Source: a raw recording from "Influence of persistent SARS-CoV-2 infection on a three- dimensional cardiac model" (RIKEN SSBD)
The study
The authors make cardiac microtissues, 3D sheets of cardiomyocytes, vascular endothelial cells and mural cells differentiated from human iPS cells (line 201B6) and kept in rocking culture. Persistently infected and uninfected (mock) tissues are filmed before and after a model of ischaemia-reperfusion. The authors used such videos to assess beat rate and contractile motion.

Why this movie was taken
It is the uninfected tissue after treatment (18 h at <0.1% oxygen, then 48 h in normal oxygen), one of four before/after recordings, one per condition. Left: living tissue in grey, transmitted light (inferred from appearance), no fluorescent label, fixed contrast. Right: computed motion map of the same field, the absolute fractional brightness difference from a running 6 s median image, lightly smoothed (black 0, white 15% or more, same scale in all four movies). It marks displaced texture, not calcium, voltage or force, and depends on local contrast. 400 frames, 0.15 s apart, 0 to 59.85 s, the whole recording, resampled from uneven frame times and shrunk 3-fold. The black frame at 56.10 s is a gap. Pixel size unknown; no pacing or stimulus recorded. Whether the before movie shows the same tissue or field is not recorded.

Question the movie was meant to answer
Does this uninfected tissue move after hypoxia-reperfusion and, if so, where, how often, how regularly and how strongly?

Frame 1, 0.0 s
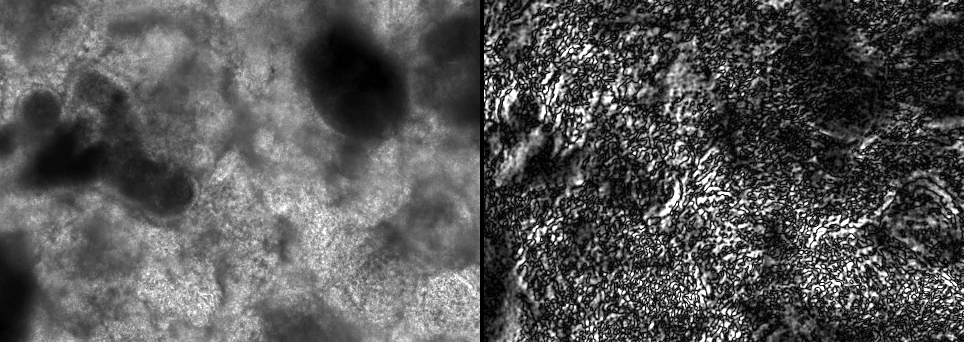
This microtissue is a sheet of human iPS-derived cardiomyocytes with vascular endothelial and mural cells. The cell types cannot be told apart here, and the dark rounded bodies are probably thicker folds or dense cell aggregates that block transmitted light. In such tissues, immature cardiomyocytes typically fire spontaneously, gap junctions pass the excitation between neighbours, and calcium entry and release make sarcomeres shorten, so coupled cells tug the whole sheet before relaxing. Hypoxia starves this machinery of ATP; reoxygenation can add oxidative stress and calcium overload, which may kill cells, uncouple them or weaken contraction. The recording asks what motion remains in uninfected tissue after 48 h of reoxygenation.

At this instant, much of the tissue sits away from its usual position: the motion map is bright through the lower sheet, around the elongated dense body and along the rim of the rounded mass at the lower right, but weaker in the upper right. Such widespread displacement fits a contraction caught in progress, with cells passively pulled along as well as cells that shorten. One frame cannot exclude slow drift, however, and the fainter areas may simply lack texture, as inside the opaque bodies. Rhythm, rate and origin remain open.

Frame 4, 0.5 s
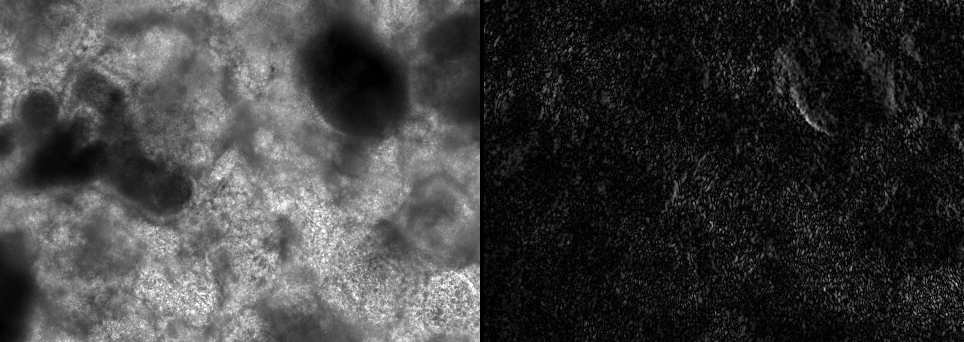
The cardiomyocytes complete a pull and then relax: displacement across the sheet stays strong at 0.15 s and falls to nearly nothing by 0.45 s. That speed argues against slow drift and supports the reading of a beat caught in progress. Underneath, calcium is probably being pumped back into the sarcoplasmic reticulum and out of the cells, so myosin releases actin and stretched tissue recoils.

The first 0.15 s is not yet a simple recoil. At 0.0 s the left of the sheet has already swung sideways while the far right has not, so the field is about 0.6% narrower; by 0.15 s the right has caught up and that narrowing is gone. The dense mass at the upper right is carried with it, away from its resting line, so its flanks, faint at first, become strongly displaced. Its rim therefore did have enough contrast to show motion, contrary to my caution for that area. Motion streaks in the central sheet turn from mostly crosswise to mostly upright with the same swing. Most of the movement is shared by the whole field, so much of this tissue may be carried by neighbours, in or beyond the field, rather than shortening itself. Rate and regularity need another beat.

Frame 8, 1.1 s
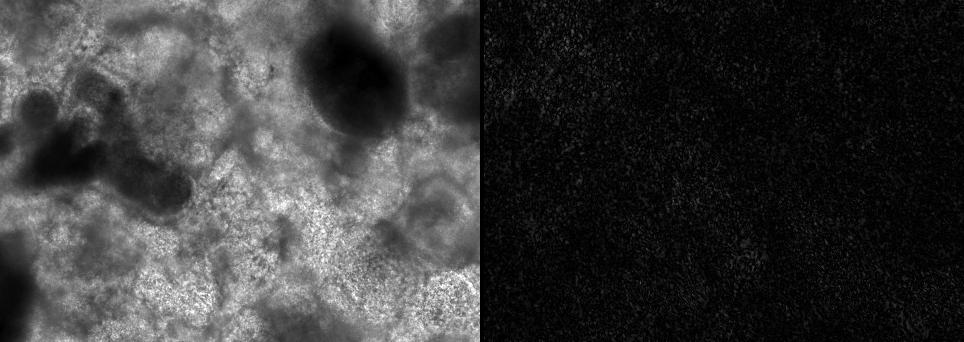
The cardiomyocytes are in the slow end of relaxation. My last note called displacement nearly gone by about 0.45 s, but a slow tail follows: the sheet lies close to its usual position by 0.9 s, yet is still creeping in the direction of the recoil at roughly an eighth of the earlier speed. A fast recoil with a slow tail could reflect lingering calcium removal and cross-bridge detachment, or simply viscous creep of cells and matrix.

The dense upper-right mass again settles last, its lower-left edge still displaced at 0.75 s when most of the sheet is nearly quiet. Its sharp edge also makes small shifts easier to detect, so this does not prove later relaxation of its own cells.

By 1.05 s no region has begun a new contraction, so this beat interval exceeds about 1 s. Probably calcium is low and spontaneously active cells are drifting toward threshold, though voltage is not recorded. The near-complete return argues against sustained contracture at this time, but low resting tension cannot be measured, and the tissue has not shown where it finally stops.

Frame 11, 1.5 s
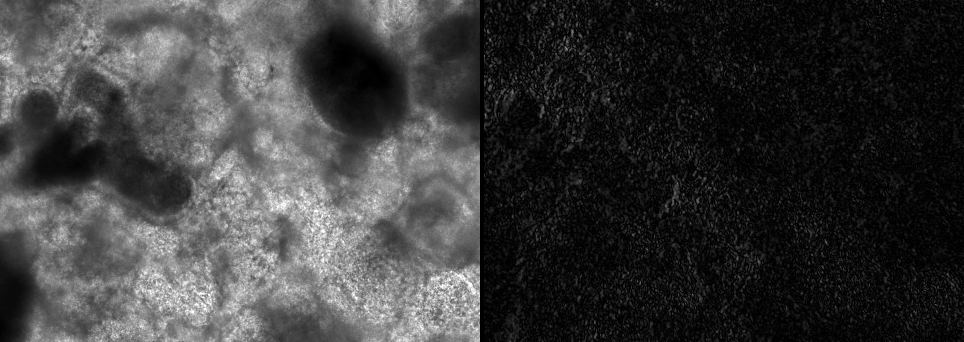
The cardiomyocytes are still completing their recoil; no second contraction can be identified. A faint displacement appears within one 0.15 s step in the upper-left sheet, the left-hand dense bodies and the blunt tip of the elongated body, holds through 1.35 s and has mostly faded by 1.5 s. Its direction shows what it is: the sheet has moved on past its usual position in the same sideways direction as the recoil, and now lies on the side opposite to the one it swung to late in the beat. The motion map shows distance but not direction, so a crossing looks like rest followed by a new movement.

The field does not narrow here; if anything it is very slightly stretched. The shift is small, roughly a seventh of the beat's displacement, and larger on the left than on the right. This fits the last elastic recoil, perhaps a small wobble of compliant tissue, since the sheet also rocks slightly during the slow tail. The step is quicker than the creep before it, however, so a weak tug from cells beyond the field cannot be excluded. There is no sound basis yet for calling it a partly conducted or refractory beat.

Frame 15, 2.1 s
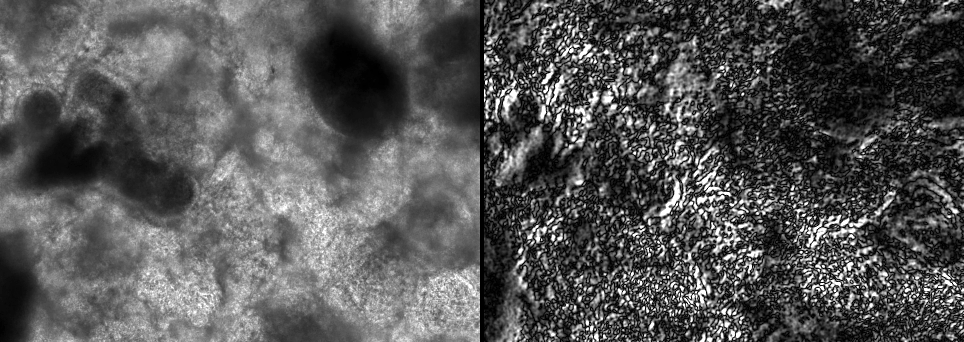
The cardiomyocytes contract together again, so the tissue still produces strong beats after hypoxia and reoxygenation. Displacement starts faintly at 1.65 s, clearest around the left-hand dense bodies, with a trace on the upper-right mass, and is strong across the field by 1.95 s. Probably an excitation spreads through gap junctions and calcium release engages myosin. How many of these cells shorten is less clear: the field moves mainly as a block, by about half a percent of its width, and narrows by about 0.6% only briefly. Some of the pull may come from tissue beyond the field.

The left does lead mechanically. At 1.8 s it has moved about twice as far as the right, and at 2.1 s it has already reversed its sideways swing while the lower-right rim has not. This rests on direction of movement, so sharper edges on the left cannot explain it, though mechanical order need not be electrical order.

At 2.1 s the pattern closely resembles the opening frame, putting the two strong beats roughly 2.1 s apart, a provisional figure from one interval. The upper-right mass has nearly lost its flank signal because it is swinging from one side of its resting line to the other, still displaced at right angles to that swing, just as at 0.0 s.

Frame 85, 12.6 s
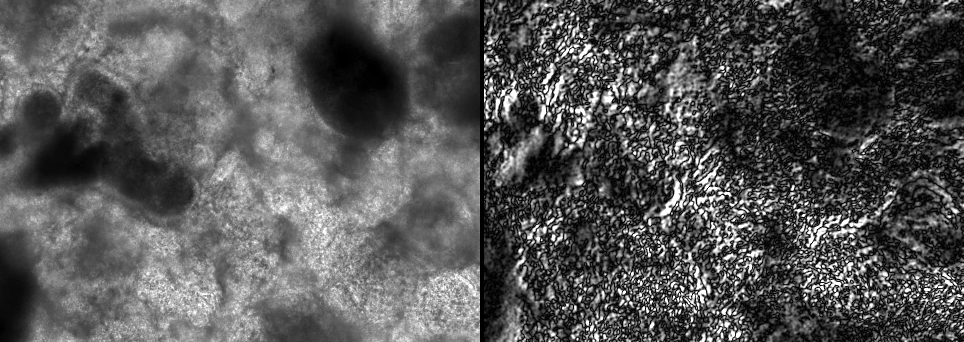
The cardiomyocytes keep a steady rhythm: one strong whole-sheet beat about every 2.1 s (roughly 29 per minute), each followed by the same fast recoil and slow tail. The tissue reaches almost the same contracted configuration at 2.1, 10.5 and 12.6 s. Every interval between lies within about 0.02 s of 2.1 s, and peak displacement varies by only a few per cent along the most repeatable direction, so neither drive nor movement visibly fails.

The weak late movement also returns at its earlier phase, again favouring the left-hand bodies and upper left around 11.8 s and fading before the sheet contracts at about 12.3 s. In every cycle the sheet again moves on past its usual position in the direction of the recoil. Its fixed timing is therefore what the end of each relaxation would produce, and no second firing per cycle is needed to explain it. A small tug from cells beyond the field at the same phase remains possible; voltage or calcium recordings would be needed to test this.

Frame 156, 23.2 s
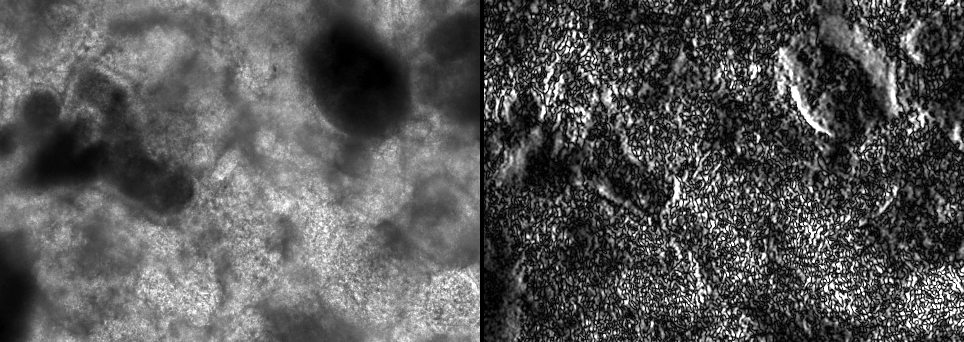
The cardiomyocytes keep beating without visible slowing. The tissue at 23.2 s shows almost the same recoil pattern as at 21.1 s, with the flanks of the upper-right mass strongly displaced, and this matches the pattern at 0.15 s. Eleven cycles of 2.1 s fit within about one frame, and each interval in this stretch is 2.09–2.12 s, suggesting a stable pacemaker.

The faint late movement also persists, rising at 22.2 s in the upper left and fading by 22.5 s, again on the far side of the usual position and so consistent with the end of recoil. At 22.8 s displacement is strongest around the left-hand bodies, with the upper-right mass strengthening by 22.9 s. The left reverses its swing about 0.1 s before the right in each of these beats, so the left-sided mechanical lead is reproducible. Passive pulling from beyond the left edge could produce it as well as earlier excitation there.

The sheet passes close to its usual position at 21.9 s, so calcium removal and cross-bridge release are probably still fast enough for relaxation between beats. The dense bodies also keep their positions in transmitted light, giving no sign of progressive contracture.

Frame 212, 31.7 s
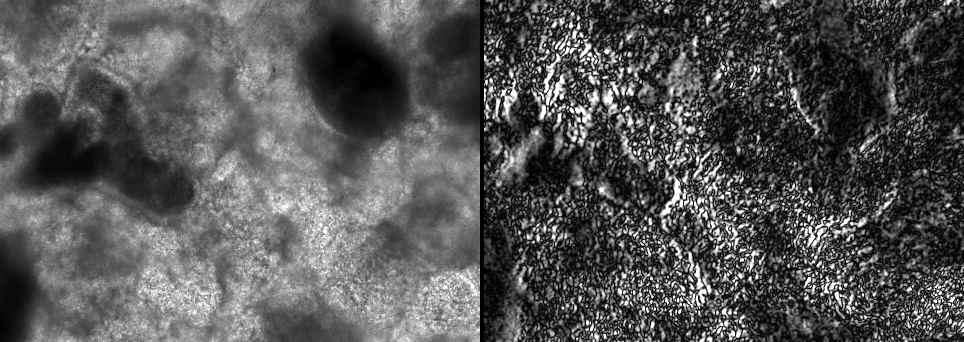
The cardiomyocytes keep the same rhythm, with no visible slowing or loss of relaxation. Strong contractions at 29.6 and 31.7 s remain about 2.1 s apart, within a frame of the earlier timing, although single intervals now scatter slightly more (about 2.08–2.16 s), which uneven frame times could explain. The sheet relaxes nearly to rest between them, and the dense bodies return to the same positions.

The contraction at 31.2 s is again clearest around the left-hand bodies, before strong displacement spans the sheet by 31.4 s, and the left again reverses about 0.1 s ahead of the right. The elongated body's long edges brighten first; by 31.7 s its tip dominates, because the tissue follows a curved path: it is pulled one way along that body's flanks, then swings across toward its tip and recoils.

The weak movement at 30.6–30.9 s marks the same edges, the left-hand bodies and elongated tip, as the contracted state at 31.7 s, but the displacement is in the opposite direction. It is not a faint copy of the beat. It again fits tissue settling past its usual position at the end of recoil, and gives no evidence that the same cells fire twice.

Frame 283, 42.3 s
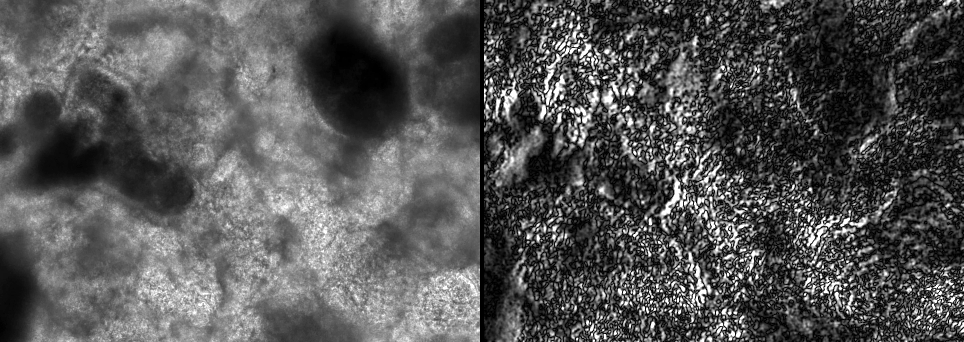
The cardiomyocytes are still contracting as one sheet, with no clear sign of weakening, fatigue or contracture. The tissue nearly repeats its contracted configuration from 31.7 s about 10.6 s later, fitting five cycles. At 40.2 s the upper-right mass's flanks are strongly displaced, but at 42.3 s, 2.1 s later, they are faint, an earlier point in the beat. The cycle is therefore slightly longer than 2.1 s, averaging about 2.14 s over these five beats, near 28 per minute. Against 2.10 s at the start this suggests a slight slowing, though single intervals scatter (about 2.07–2.21 s) and uneven frame times contribute.

The tissue is almost still by 41.0 s, so relaxation remains effective. The weak movement, seen at 41.6 s, again involves the upper left and the elongated tip on the far side of the usual position, and has largely faded by 41.7 s.

At 42.0 s the left-hand bodies and upper-right flanks are already displaced together, but the left still reverses its swing slightly before the right. The mechanical lead therefore persists, while the onset of the pull may cross the field faster than these samples resolve.

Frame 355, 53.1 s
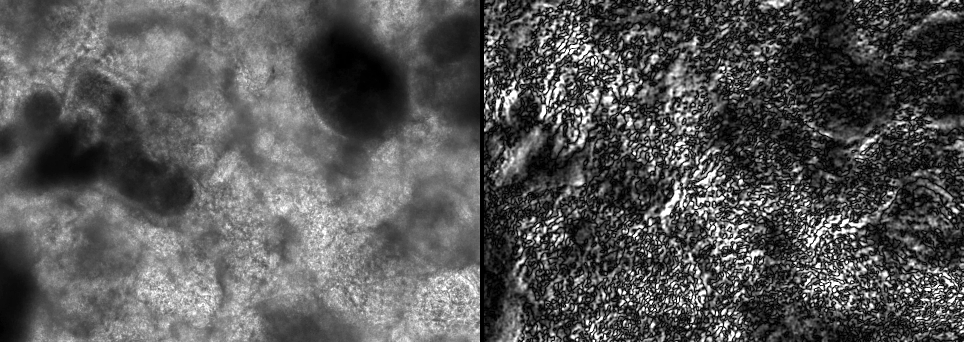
The cardiomyocytes still contract the whole sheet strongly and relax almost fully, with no visible weakening or contracture. The pacemaker appears slightly slower: the contracted pattern recurs 10.8 s after 42.3 s but marginally earlier in the beat, so five cycles average about 2.17 s, near 28 per minute, against about 2.10 s early on and 2.14 s in between. The five intervals lie within about 0.02 s of one another, so a gradual drift of about 3% is a better reading than a single fixed rate, unless the recording's uneven timing itself drifts. Changing temperature, metabolism or pacemaker currents could cause it; hypoxic injury is not specifically implicated.

The faint movements before this beat are two stages of relaxation, not a small copy of contraction. At 51.8 s the displaced long edges and upper-right mass still belong to the tail of the previous recoil. By 52.4 s the tip and left-hand bodies lie slightly beyond the usual position. The strong contraction at 52.8 and 53.1 s marks the same edges in the same order, but the tip state at 53.1 s is displaced the opposite way from that at 52.4 s, so shared contracting cells cannot be inferred.

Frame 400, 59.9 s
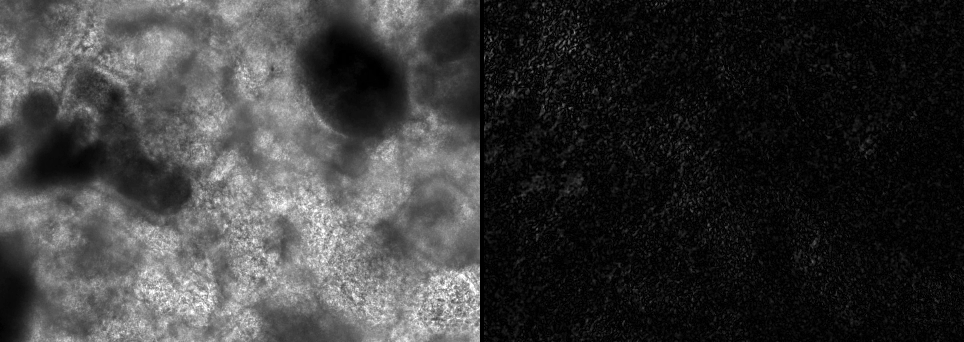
The cardiomyocytes complete another strong beat, and the recording ends with the sheet nearly at rest, so relaxation is still effective. The last two beats differ from those before. At the end of the pull the sheet swings about 25–30% farther sideways than usual, and the motion fades sooner, reaching near background about 0.5–0.6 s after the reversal. The last cycle is also short: the recoil pattern at 57.8 s returns near 59.6 s, about 1.85 s rather than 2.1–2.2 s later. My suggested slow drift therefore does not continue steadily. A change in pacemaker or contraction could underlie this, but these beats follow the recording gap at 56.1 s; uneven timing could shorten the interval, though it would not obviously enlarge the swing.

The weak movement at 58.5 s again favours the left-hand bodies and elongated tip and fits the end of recoil. By 58.8 s faint displacement has moved to the long edges and upper-right mass in the direction of the next pull, so this is probably the start of the full beat that is strong by 59.1 s.

Overall, this uninfected tissue keeps one strong beat per cycle after hypoxia and reoxygenation, followed by a fast recoil and a slow tail. Whether treatment changed contraction strength cannot be judged from this recording alone.

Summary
Uninfected cardiomyocytes move the microtissue as one sheet, spontaneously as far as the record shows. Probably pacemaking cells excite their neighbours through gap junctions, calcium release engages myosin, and calcium removal then lets the tissue recoil. The field moves mainly as a block and narrows by only about 0.6%, briefly, so part of it may be carried by tissue beyond the view.

A contraction is caught at 0.0 s. The tissue recoils quickly by 0.45 s and creeps on through its usual position at about 0.9–1.05 s. A faint movement at about 1.2–1.5 s, strongest in the upper left, is best read as the end of this recoil, before the next beat at about 1.7–2.1 s. Every cycle repeats this sequence.

The recording shows 29 strong bursts and no missed beat. Spacing is about 2.10 s early, 2.14 s around 32–42 s, 2.17 s later, and about 1.85 s at the end. The left leads the right by about 0.1 s as the swing reverses, in every complete beat. The upper-right mass often gives two displacement peaks per beat because it swings from one side of its resting line to the other. The sheet is nearly still again at 59.9 s, with no visible contracture.

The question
Mostly answered. The tissue clearly moves after hypoxia-reperfusion: displacement spans the sheet at 0.0, 12.6 and 42.3 s, and falls close to background at 1.5 and 59.9 s. Opaque interiors cannot be scored. Strong beats come about 28 times per minute and regularly, with slight gradual lengthening and one short final interval; uneven frame timing limits finer claims. There is no good evidence for a second, weak contraction in each cycle.

Strength is only relative. Displacement is about half a percent of the field's width and stays nearly constant until the last two beats, which swing about 25–30% farther sideways; force is not measured. The uninfected recording before treatment shows only five strong beats in the minute, about 9–21 s apart, but what looks like a different field, so the faster rhythm here cannot be attributed to treatment.

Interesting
1. The sheet does not simply return and stop: late in each cycle it moves past its usual position in the direction of recoil, by about a seventh of the beat's displacement. Elastic settling or a small wobble of compliant tissue would do this; a weak tug from cells beyond the field is less likely but possible. The direction is fairly certain, the cause is not. Wide-field voltage and calcium imaging, with a myosin inhibitor, would separate these.

2. The tissue follows a curved path, and the left leads the right. Excitation may arrive from the left, or the left may be pulled first by tissue outside the view. In other iPS-cardiomyocyte sheets, the order of contraction did not always follow the order of excitation (PMC7511828). The order of movement is fairly certain. Fast vector tracking with calcium imaging, then cutting mechanical links, could test its cause.

3. Beat intervals lengthen by about 3% over the minute, then the last shortens while the final two beats swing farther and settle sooner. Pacemaker currents, temperature or a competing pacemaker could cause this, but the gap at 56.1 s comes just before. My confidence in the cause is low. Longer recordings with hardware timestamps, temperature control and electrodes would test it.

